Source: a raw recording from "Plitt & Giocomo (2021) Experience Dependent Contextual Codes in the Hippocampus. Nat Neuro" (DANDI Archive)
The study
Head-fixed mice ran virtual linear tracks blended between two extremes (morph 0 and 1) during two-photon imaging of hippocampal CA1 through an implanted cannula. Groups trained mainly on the extremes or on all morphs equally were compared, to ask how prior experience shapes the representation of position and context.

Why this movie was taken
It is one of many recordings in that collection, not chosen for what it shows. Awake male mouse F2 (CaMKII-cre, frequent morph group) runs for rewards. GCaMP6f in excitatory neurons of the pyramidal layer brightens as calcium rises. Left: fluorescence. Right: rise above each pixel's clip median, divided by local noise; fine speckle is noise. 140 frames, 0-44.95 s, about 0.32 s apart; scale not recorded. Laps: 34 (morph 1) to 0.5 s; 35 (morph 1) 2.8-17.3 s; 36 (morph 0.5) 20.0-35.5 s; 37 (morph 1) from 37.9 s. Rewards: 10.5 and 29.9 s. Licking: 6.0-12.2, 24.2-31.4, 42.8-45.0 s. Running is slowest near 10-12 and 30-32 s. Five raw frames averaged per frame, 2x2 binning, rigid alignment and temporal smoothing blur fast events; steadily bright cells are suppressed at right.

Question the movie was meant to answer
Which cells, if any, become active, when, and does activity relate to track position, morph, running or reward?

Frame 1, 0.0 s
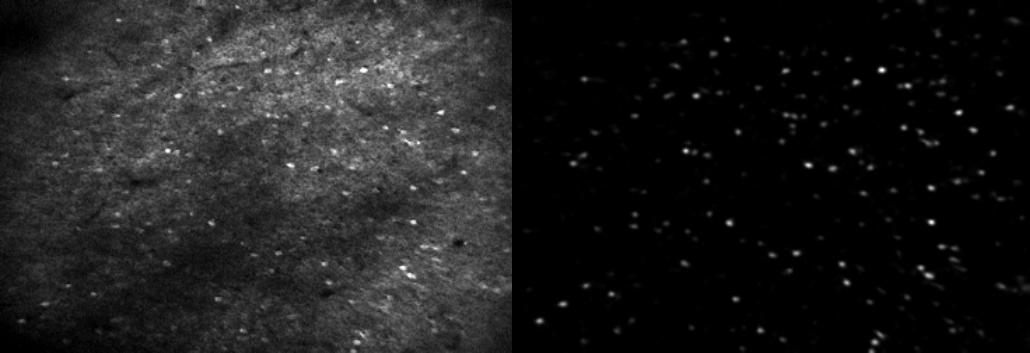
The tissue is the CA1 pyramidal layer, a sheet of excitatory neurons whose GCaMP6f brightens when spikes let calcium in through voltage-gated channels. The indicator rises quickly and decays over hundreds of milliseconds, so a bright soma reports recent firing, most readily a burst. In other work, CA3 and entorhinal inputs, shaped by local inhibition, let each place cell fire in a restricted part of a track while most neighbours stay quiet. Many such cells also change their rate or field location when context changes. Here the mouse runs two morph 1 laps with a morph 0.5 lap between them, so a context-selective cell could differ at the same position, while reward, licking and speed changes offer competing explanations.

The mouse is now finishing lap 34 in morph 1, and dozens of scattered cells are above their own baseline, a few strongly, among a much larger dim population. Active somata are interspersed with quiet ones rather than forming one block, as expected where neighbours need not share place fields. A few elongated signals toward one edge are probably processes or obliquely cut cells. These cells could be coding the track's end, running or a brief population burst; one moment cannot separate these, and later laps must show which cells return.

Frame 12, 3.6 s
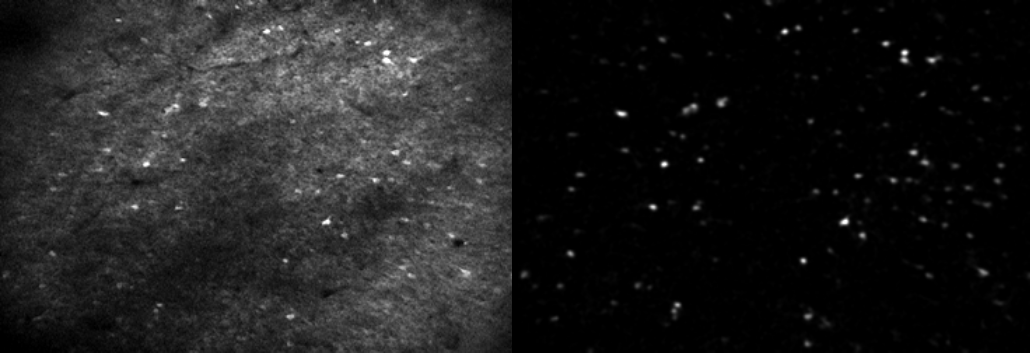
The active population is handing over from one set of cells to another as lap 34 ends and lap 35 begins. Most of the bright end-of-lap somata stay lit just past the lap's end, then fade over about a second, the pace expected when firing stops and GCaMP6f decays. Different scattered cells replace them in overlapping waves. Two touching somata brighten by 1.9 s, between laps, and remain bright into the start of morph 1; others, including one strong central cell, come up only around 3.6 s. Vessel shadows stay put, so lateral drift is an unlikely cause.

This staggered turnover weakens my earlier idea of a single brief population burst and fits neurons tuned to successive positions, probably through changing CA3 and entorhinal drive under inhibition. The pair rose before lap onset, so start-of-track cues alone cannot explain it; elapsed time, running or the transition itself might. No licking or reward occurs here, so neither readily explains the handover. Repetition at later lap starts is the test.

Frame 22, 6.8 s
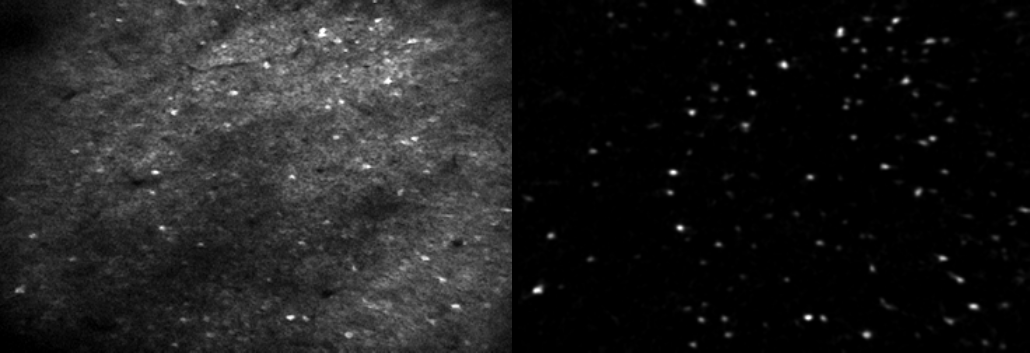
The CA1 population keeps passing activity from one sparse set of cells to the next as the mouse advances through the early part of lap 35. The touching pair and the strong central cell fade over roughly one to two seconds and are nearly gone by 6.1 s, while other somata peak near 4.5 s, 5.2 s or 5.8 s. This fits each neuron being driven past threshold over its own stretch of track, though elapsed time remains possible on a single pass.

Firing durations differ. One soma near the lower edge lights by 4.2 s and is still bright at 6.8 s, probably from repeated bursts, since GCaMP6f alone should decay sooner. Another, at the opposite side, brightens at 5.2 s, dims, then returns stronger at 6.8 s, so not every cell has one simple field.

Licking starts at 6.0 s without a field-wide surge. Several cells were already active at 5.8 s; only those rising afterward could be lick- or anticipation-related, and reward has not yet come.

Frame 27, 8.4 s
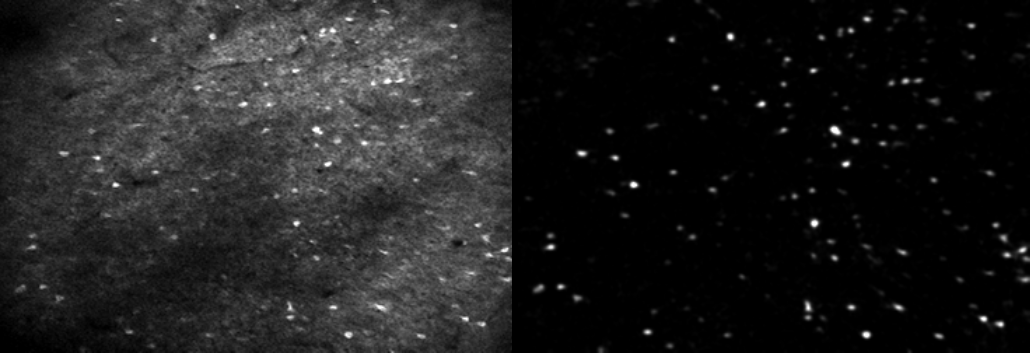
As the mouse nears the middle of lap 35 and slows from about 50 to 30 cm/s, the CA1 population recruits far more cells than it loses. The number of clearly active somata roughly doubles between 6.8 and 8.4 s, while cells turn over at about their earlier pace. Somata bright at 6.8 s mostly dim over half a second to a second, as expected once firing stops and calcium is cleared. The cell that had returned at 6.8 s instead strengthens to a peak at 7.4-7.8 s and is half faded by 8.4 s, so its second bout outlasts its first.

Recruits start at different moments: one lower-edge soma strengthens from 7.1 s, others appear at 7.4 s, and several central cells rise only around 8.1 s. Neighbouring cells at one margin join successively from 7.8 s, perhaps through shared input or by chance; most recruits remain scattered.

Reward cannot be the cause, since it comes two seconds later, but its approach might be: in other work CA1 over-represents reward locations (PMC9636178). Licking continues throughout and the tissue deforms slightly with it, so a small focal change could add dim signals. The staggered bright recruits fit position or anticipation better.

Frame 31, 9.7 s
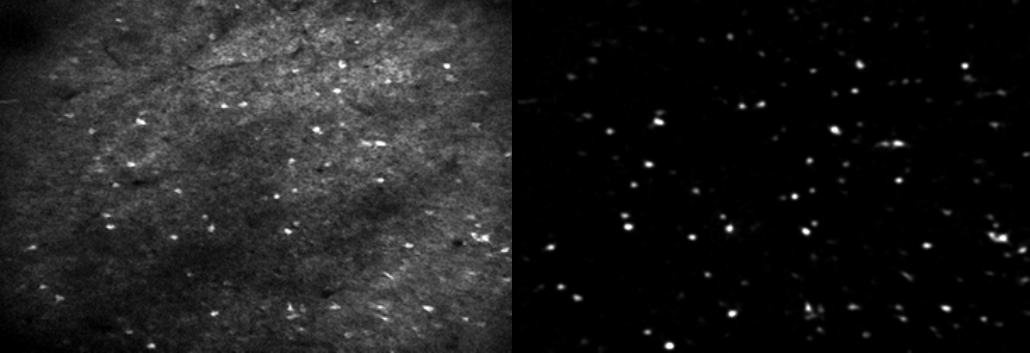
The CA1 population continues its relay as the mouse nears reward, so firing is being reassigned among cells before any reward arrives. Several strong somata at 8.4 s, including a central one and one near the lower edge, fade over about a second, while recruits join at staggered times: a second lower-edge soma is strong by 9.1 s, and others strengthen only at 9.4-9.7 s.

In one adjacent pair, both cells brighten by 8.7-9.1 s, but one dims by 9.7 s as its partner stays strong, so proximity does not enforce identical firing. Three aligned somata instead fade together, perhaps from shared drive or chance. One central cell stays bright throughout, which suggests repeated firing, perhaps in a broad field or because slowing prolongs its stay there.

These late recruits cannot be responding to reward delivery, but position, anticipation and deceleration now coincide. In other work, some hippocampal cells fire on approach to reward; only comparison with lap 36 could support that here.

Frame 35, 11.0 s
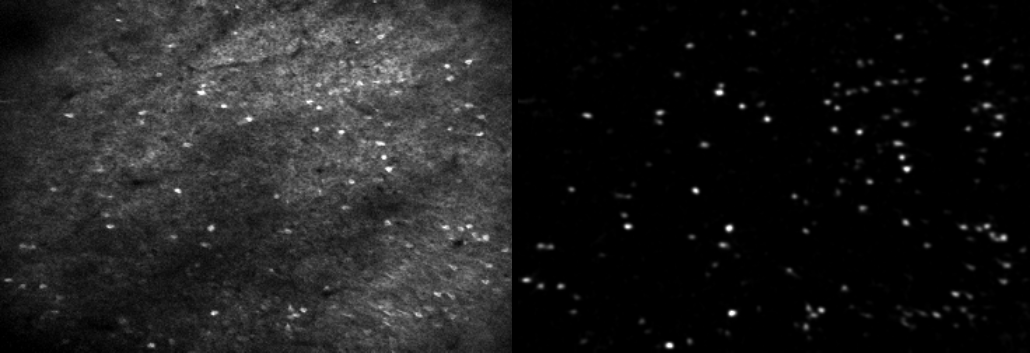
As the mouse slows almost to a stop and receives its reward at 10.5 s, strong firing in the CA1 population wanes. Strongly active somata halve, from about 20 to 10, between 10.3 and 11.0 s, while the total number with any detectable rise barely changes, so the ensemble becomes dimmer rather than larger. Several approach-phase somata fade over about a second, and some replacements, including one that is faint at 10.0 s and strong by 10.3 s, start before reward and so cannot be responses to it. A dimmer set takes their place at 10.7-11.0 s, scattered toward one side and including a loose row of somata.

This late set could carry reward-related or stopping-related drive. In other work, sharp-wave ripples recruit hippocampal assemblies (PMC9640218), but smoothing hides such timing. The tissue, displaced slightly since licking began, relaxes at just this moment, so a small focal change is a serious alternative for the dim cells. Licking began 4.5 s earlier, so its onset is a poor trigger.

The central cell and two lower-edge cells stay bright across delivery, consistent with sustained firing while position barely changes. The slowing near 30 s in lap 36 will test whether this group returns.

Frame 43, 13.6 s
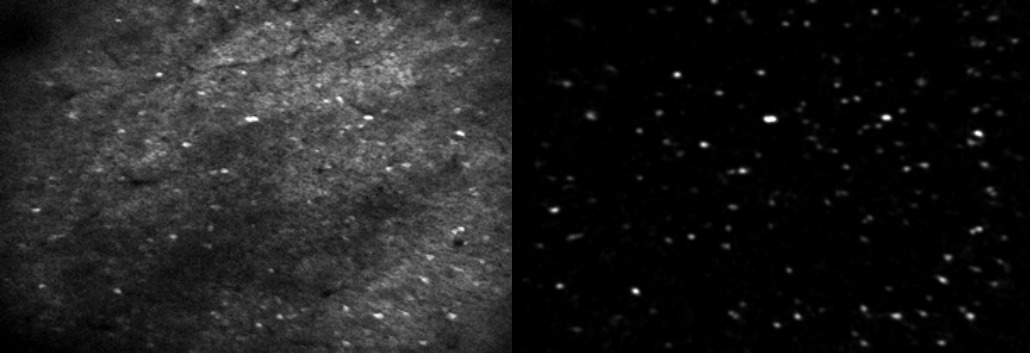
While the mouse stands almost still to consume, the CA1 relay nearly stalls, then restarts as running resumes. From about 11.0 to 12.3 s the ensemble changes little except by dimming: around 11.6 s only about four somata join and four drop out per second, against ten or more earlier. Time keeps passing and licking continues to 12.2 s, so neither of those alone moves the relay on; advancing position or running fits better. The dim group with its loose row thins by 12.0 s. The central cell and the two lower-edge cells dim from 11.0 s to about half by 12.0-12.3 s, while the mouse is still slow and licking, so they were not simply signalling low speed or licking.

One soma rises at about 11 s, before licking ends, peaks around 12.0 s and then fades. Another is strong by 12.0 s and remains so. From 12.6 s an already active cell appears to be joined by a touching partner, and several scattered somata are strong by 13.3 s. These later recruits could code positions beyond the reward, or resumed running, since both begin together. Lap 36 after 32 s is the comparison to make.

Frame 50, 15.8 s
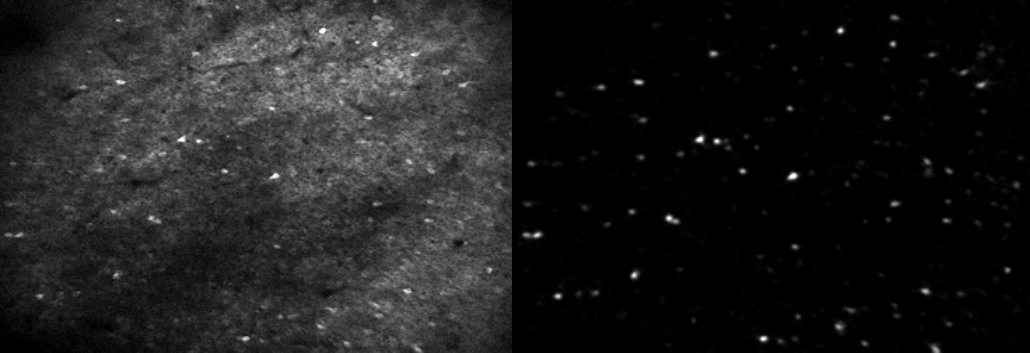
The CA1 population continues its relay into the last part of lap 35, with no licking or reward to drive it. The touching pair from the previous note, strong until 13.9 s, dims together and is faint by 14.9 s. Most other 13.6 s leaders also fade although the mouse is speeding up, so these cells were not simply signalling resumed running. Turnover is brisk again now that the mouse is moving. Position therefore fits better, though elapsed time since reward still competes.

Recruits overlap rather than switch as a block. One soma peaks around 13.9-14.9 s, a nearby one peaks at 14.2 s and fades within about a second, and another is strong from 14.9 s and gains a weaker adjacent partner by 15.2 s. Two closely spaced somata and a strong central cell emerge only at 15.5-15.8 s. Nearby cells thus peak at different times, probably because each integrates its own CA3 and entorhinal input under inhibition, rather than sharing one local drive. The late part of lap 36 must show whether this order repeats.

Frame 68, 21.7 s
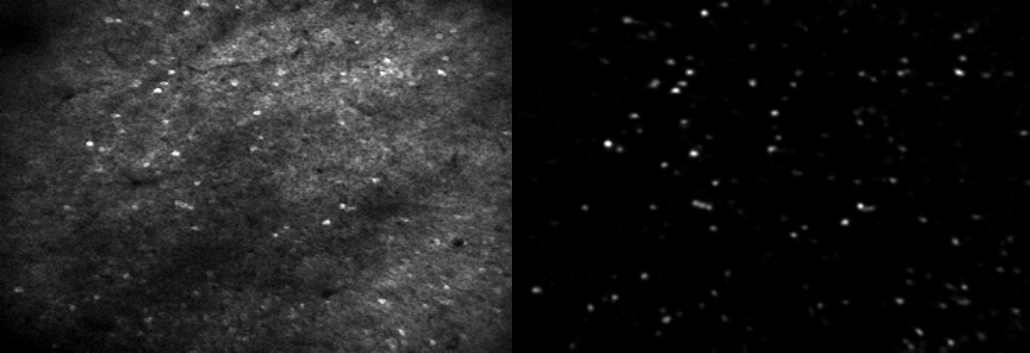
The CA1 population keeps relaying activity through the end of lap 35, the gap between laps, which the mouse crosses at 30-40 cm/s, and the start of the morph 0.5 lap. The closely spaced somata and central cell from 15.8 s fade between about 16.8 and 17.8 s. In the gap, two widely separated somata that fired in the previous gap, at 1.0 and 1.6 s, fire again at 18.1 s, so some gap activity repeats. Position on the previous or coming track, running or the transition could drive it.

Within lap 36, early-track cells of lap 35 return. One member of the touching pair that bridged the start of lap 35 is active at 20.4 s, while its partner stays silent. The strong central cell fires again at 21.0 s, about 48 cm along the track against 52 cm in lap 35, and at least two other somata return at the same place. These returns are the first repetition to support place-tuned drive, and they cross from morph 1 to morph 0.5. Time since lap onset is also matched, so it remains possible. Most active cells are nonetheless new.

By 21.7 s another scattered group is strong, with a short row of weaker, touching signals. Neither licking nor reward occurs here.

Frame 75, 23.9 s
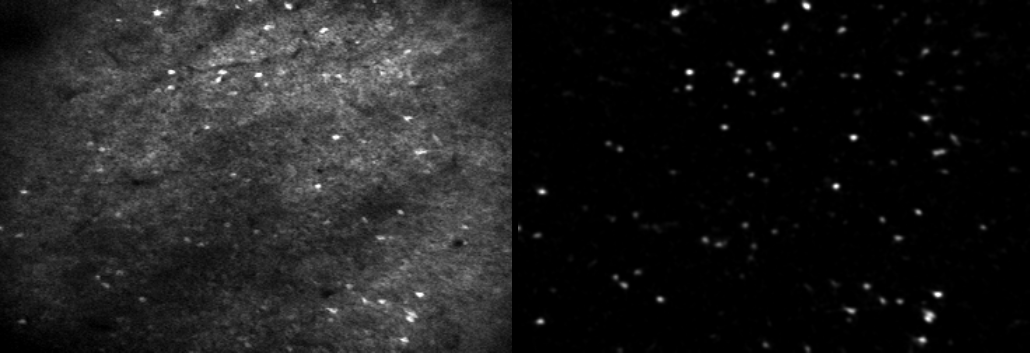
The CA1 population relays activity through the early stretch of lap 36, replacing most of its strong cells within about two seconds and again reusing a few cells at their lap 35 positions. In one adjacent pair, the first soma peaks at 22.0 s, about 90 cm along the track; the same cell fired at about 102 cm in lap 35. Its partner, strong by 22.3 s, was nearly silent then, so neighbours can differ in whether they return. The partner outlasts the first, which suggests overlapping but offset fields. The row of touching signals instead brightens and fades together by 23.3 s, so it could be cells with shared drive or one neuron's process.

By 23.3-23.9 s new somata take over, including several near the lower edge, which strengthen in a loose cluster. One soma peaks at 23.9 s at about 178 cm, exactly where it fired in lap 35. One soma stays bright throughout while a close neighbour fades and another rises, so firing duration again varies.

These recruits precede licking onset at 24.2 s, so licking cannot have triggered them, though anticipation might. The returns favour position, or time since lap onset, and show that some cells keep their place between morph 1 and morph 0.5; new partners leave room for a morph effect.

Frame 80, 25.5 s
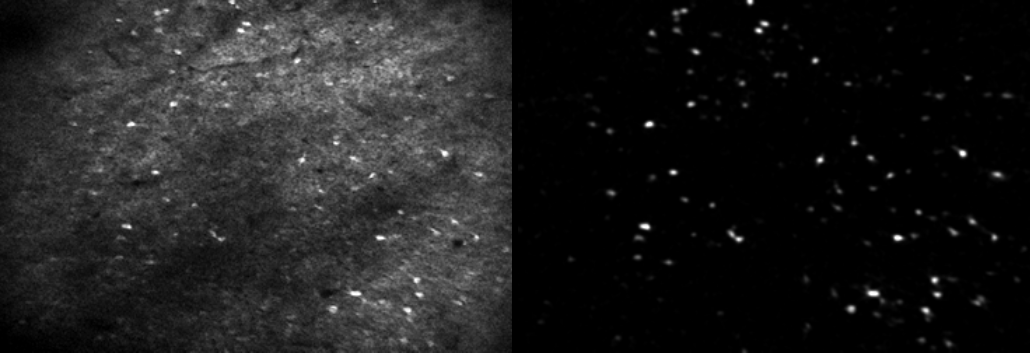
The CA1 population keeps handing activity on as the mouse starts licking at 24.2 s, without a field-wide surge, as at lick onset in lap 35. Lick onset therefore does not reset the relay. One soma toward the lower side jumps in brightness at 24.3 s, but it was already faintly active at 23.9 s, so its rise began before licking. It stays strong to 25.5 s, probably through repeated firing, while a close neighbour peaks around 24.6-24.9 s and fades.

Other recruits are staggered: one soma is strong from about 24.9 s, two more by 25.2 s, and another only at 25.5 s. Two of the recruits are returning cells: one peaks at about 214 cm against 201 cm in lap 35, the other at 238 against 244 cm. Both follow lick onset by about a second less than they did then, so they keep their place better than their timing relative to licking. Several 23.9 s leaders dim over about a second. In the touching lower-edge pair, one cell fades ahead of its partner, again suggesting separate input integration.

Some recruits could reflect anticipation, but the staggered timing and the returns fit advancing position better, with time since lap onset still an alternative.

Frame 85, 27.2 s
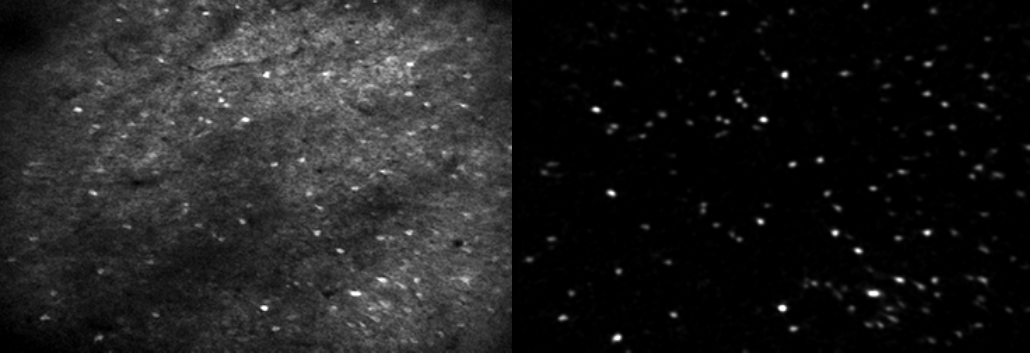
The CA1 population keeps replacing its strong cells as the mouse moves through lap 36 while licking steadily, so a constant behaviour again accompanies a changing ensemble. Toward the lower side, one soma strong at 25.5 s fades over about a second while a close neighbour rises from faint at 25.9 s to strong by 26.5 s. Another peaks around 26.2-26.5 s and dims by 27.2 s, while two nearby somata only emerge from 26.5 s and are strongest at 27.2 s. These offsets fit cells driven at successive positions. The brightest lower-side soma stays on throughout, probably firing repeatedly.

From 26.5 s many weaker signals also join, including elongated ones near the lower margin that may be processes or obliquely cut cells. This broadening precedes reward by nearly three seconds, so weak, widespread recruitment need not mean reward. The mouse is near 295 cm, as it was at 11.0 s, but almost none of the dim cells are the same, so this is not a shared ensemble for that place. The tissue is also at its greatest licking-related displacement, so a focal change is a serious explanation alongside position or anticipation.

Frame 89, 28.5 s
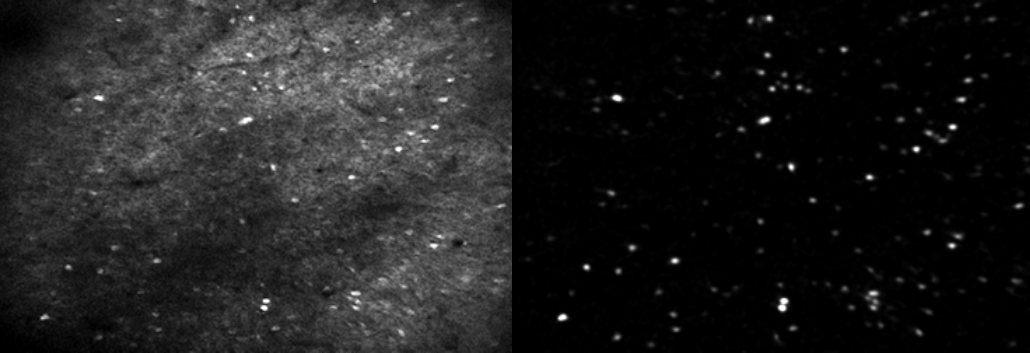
The CA1 population keeps handing activity on during the last stretch before reward, and the broad, weak recruitment seen at 27.2 s thins by 28.5 s. It came and largely went within about two seconds, before reward, so reward does not explain it. The tissue displacement that accompanies licking eases over the same interval, so a brief focal change is at least as likely as passing position-tuned drive.

The two somata strongest at 27.2 s fade over about a second, and the brightest lower-side soma finally dims as a small cluster beside it emerges by 28.5 s. New cells rise at staggered times: the steady lower-edge soma gains a touching partner from 27.5 s, strong by 27.8 s, and the bright central cell appears to gain one from 28.1 s. Such overlap suggests offset or broad firing fields, perhaps from partly shared input.

One soma of the touching pair active after the first reward, where it peaked at about 333 cm, fires again and peaks at 334 cm by 28.5 s. It followed reward in lap 35 and precedes it now, and its delay from lap onset is two seconds shorter, so it holds its place rather than its timing. For the other recruits, position and anticipation remain the candidates.

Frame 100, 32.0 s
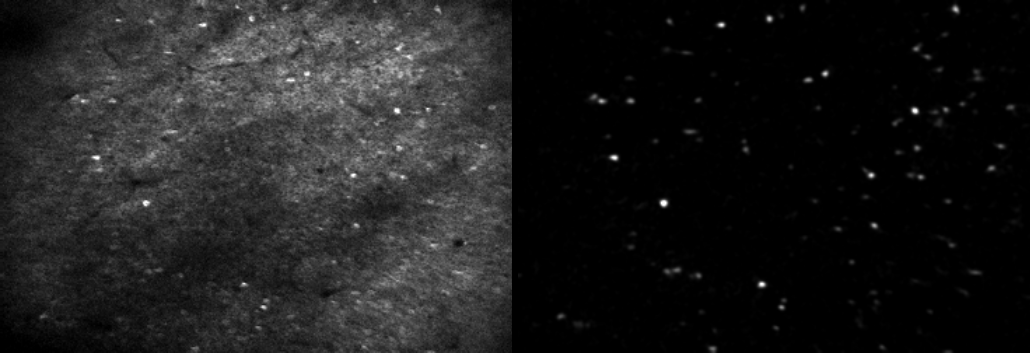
As the mouse slows and is rewarded at 29.9 s, the CA1 relay nearly stalls, as it did during the slow stretch of lap 35: few new cells fire while those already active decay. Clearly active somata fall from more than thirty before reward to about a dozen by 31.0-31.7 s. Two stalls at two places, 303 and 376 cm, suggest that running or movement along the track drives the turnover, rather than a clock. Lap 35 was slower still yet kept more cells active, so slowing alone does not set their number.

The lower-side cluster peaks around 29.1 s and the central touching pair fades before delivery, so reward triggers neither. The lower-edge pair stays bright across delivery, then fades unevenly by 32.0 s; these are not the lower-edge cells of lap 35, which are silent here. The central cell that spanned the first reward does fire again. It is silent at its lap 35 position of 291 cm, rises from 28.8 s and peaks at 29.4 s near 360 cm, so it may code reward approach or slowing. In other work, some CA1 fields follow a moved reward while others keep their track place (PMC12229899). Overall, though, the cells active around the two rewards overlap no more than chance.

Turnover then resumes: one soma, faint at 30.7 s, is strong by 31.4 s, and scattered others join by 32.0 s, probably with movement beyond the reward.

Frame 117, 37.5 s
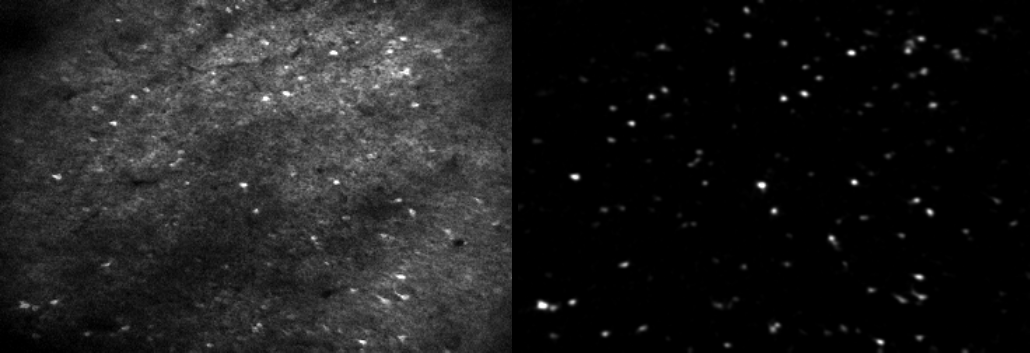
The CA1 population speeds up its relay again as the mouse runs out the end of lap 36 and on through the gap between laps, without licking or reward. A touching pair, strong at 33.0 s, dims unevenly and is faint by 35.6 s; one of its cells peaks at about 396 cm, against 393 cm in lap 35, so a few late-track cells also keep their place. Most others do not return. A tight cluster and a central soma light up by 34.9 s, are still bright just past lap end at 35.6 s, then fade by 36.5 s. This fits late-track drive that stops, with some calcium decay.

A different short row of somata is bright at 36.5 s and faint by 37.5 s, so its activity peaks between laps. Another central soma, faint at 36.5 s, is strong by 37.5 s, while an active soma nearby gains a neighbour. The two somata that fired in both earlier gaps are silent in this one. Those gaps followed morph 1 laps and this one follows morph 0.5, so the preceding track may shape gap activity, though one case cannot exclude chance. Because lap 37 has not begun, its cues probably cannot explain these recruits; running, elapsed time or transition-related input could. Their fate after lap onset is the next test.

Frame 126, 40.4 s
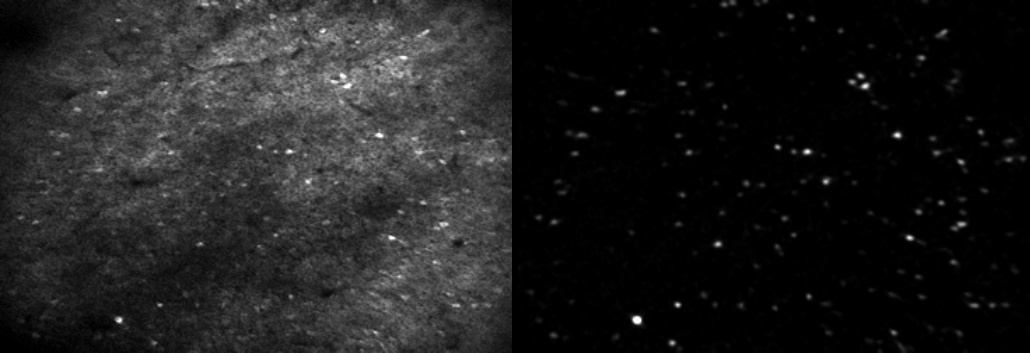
The CA1 population carries its relay across the start of lap 37 without resetting, then replaces most of its strong cells within about two seconds. The central soma that was strong before lap onset stays bright through 38.5 s and mostly fades by 39.8 s, so its firing bridges the transition but does not continue along the track. Another soma is absent at 37.5 s, strong by 38.2 s and fading from 38.8 s, a brief bout that early morph 1 cues or resumed input could drive.

A few early-track cells return. One soma peaks at 39.1 s, about 51 cm along the track, having fired at about 37 and 48 cm in laps 35 and 36. Another near the lower edge peaks at 39.5 s at about 64 cm, as it did near 52 cm in lap 35 but not at all in the morph 0.5 lap, a single candidate for morph preference. The strong central cell of laps 35 and 36 comes back only weakly, and so does the pair member beside the early track, so even in morph 1 a cell's response varies between laps.

A different lower-edge soma becomes strong by 39.5 s and remains so, probably through repeated firing; it is not the long-firing cell of lap 35. A compact trio rises together by 40.1 s, perhaps from shared input, but one member becomes strongest by 40.4 s. Neither licking nor reward occurs here.

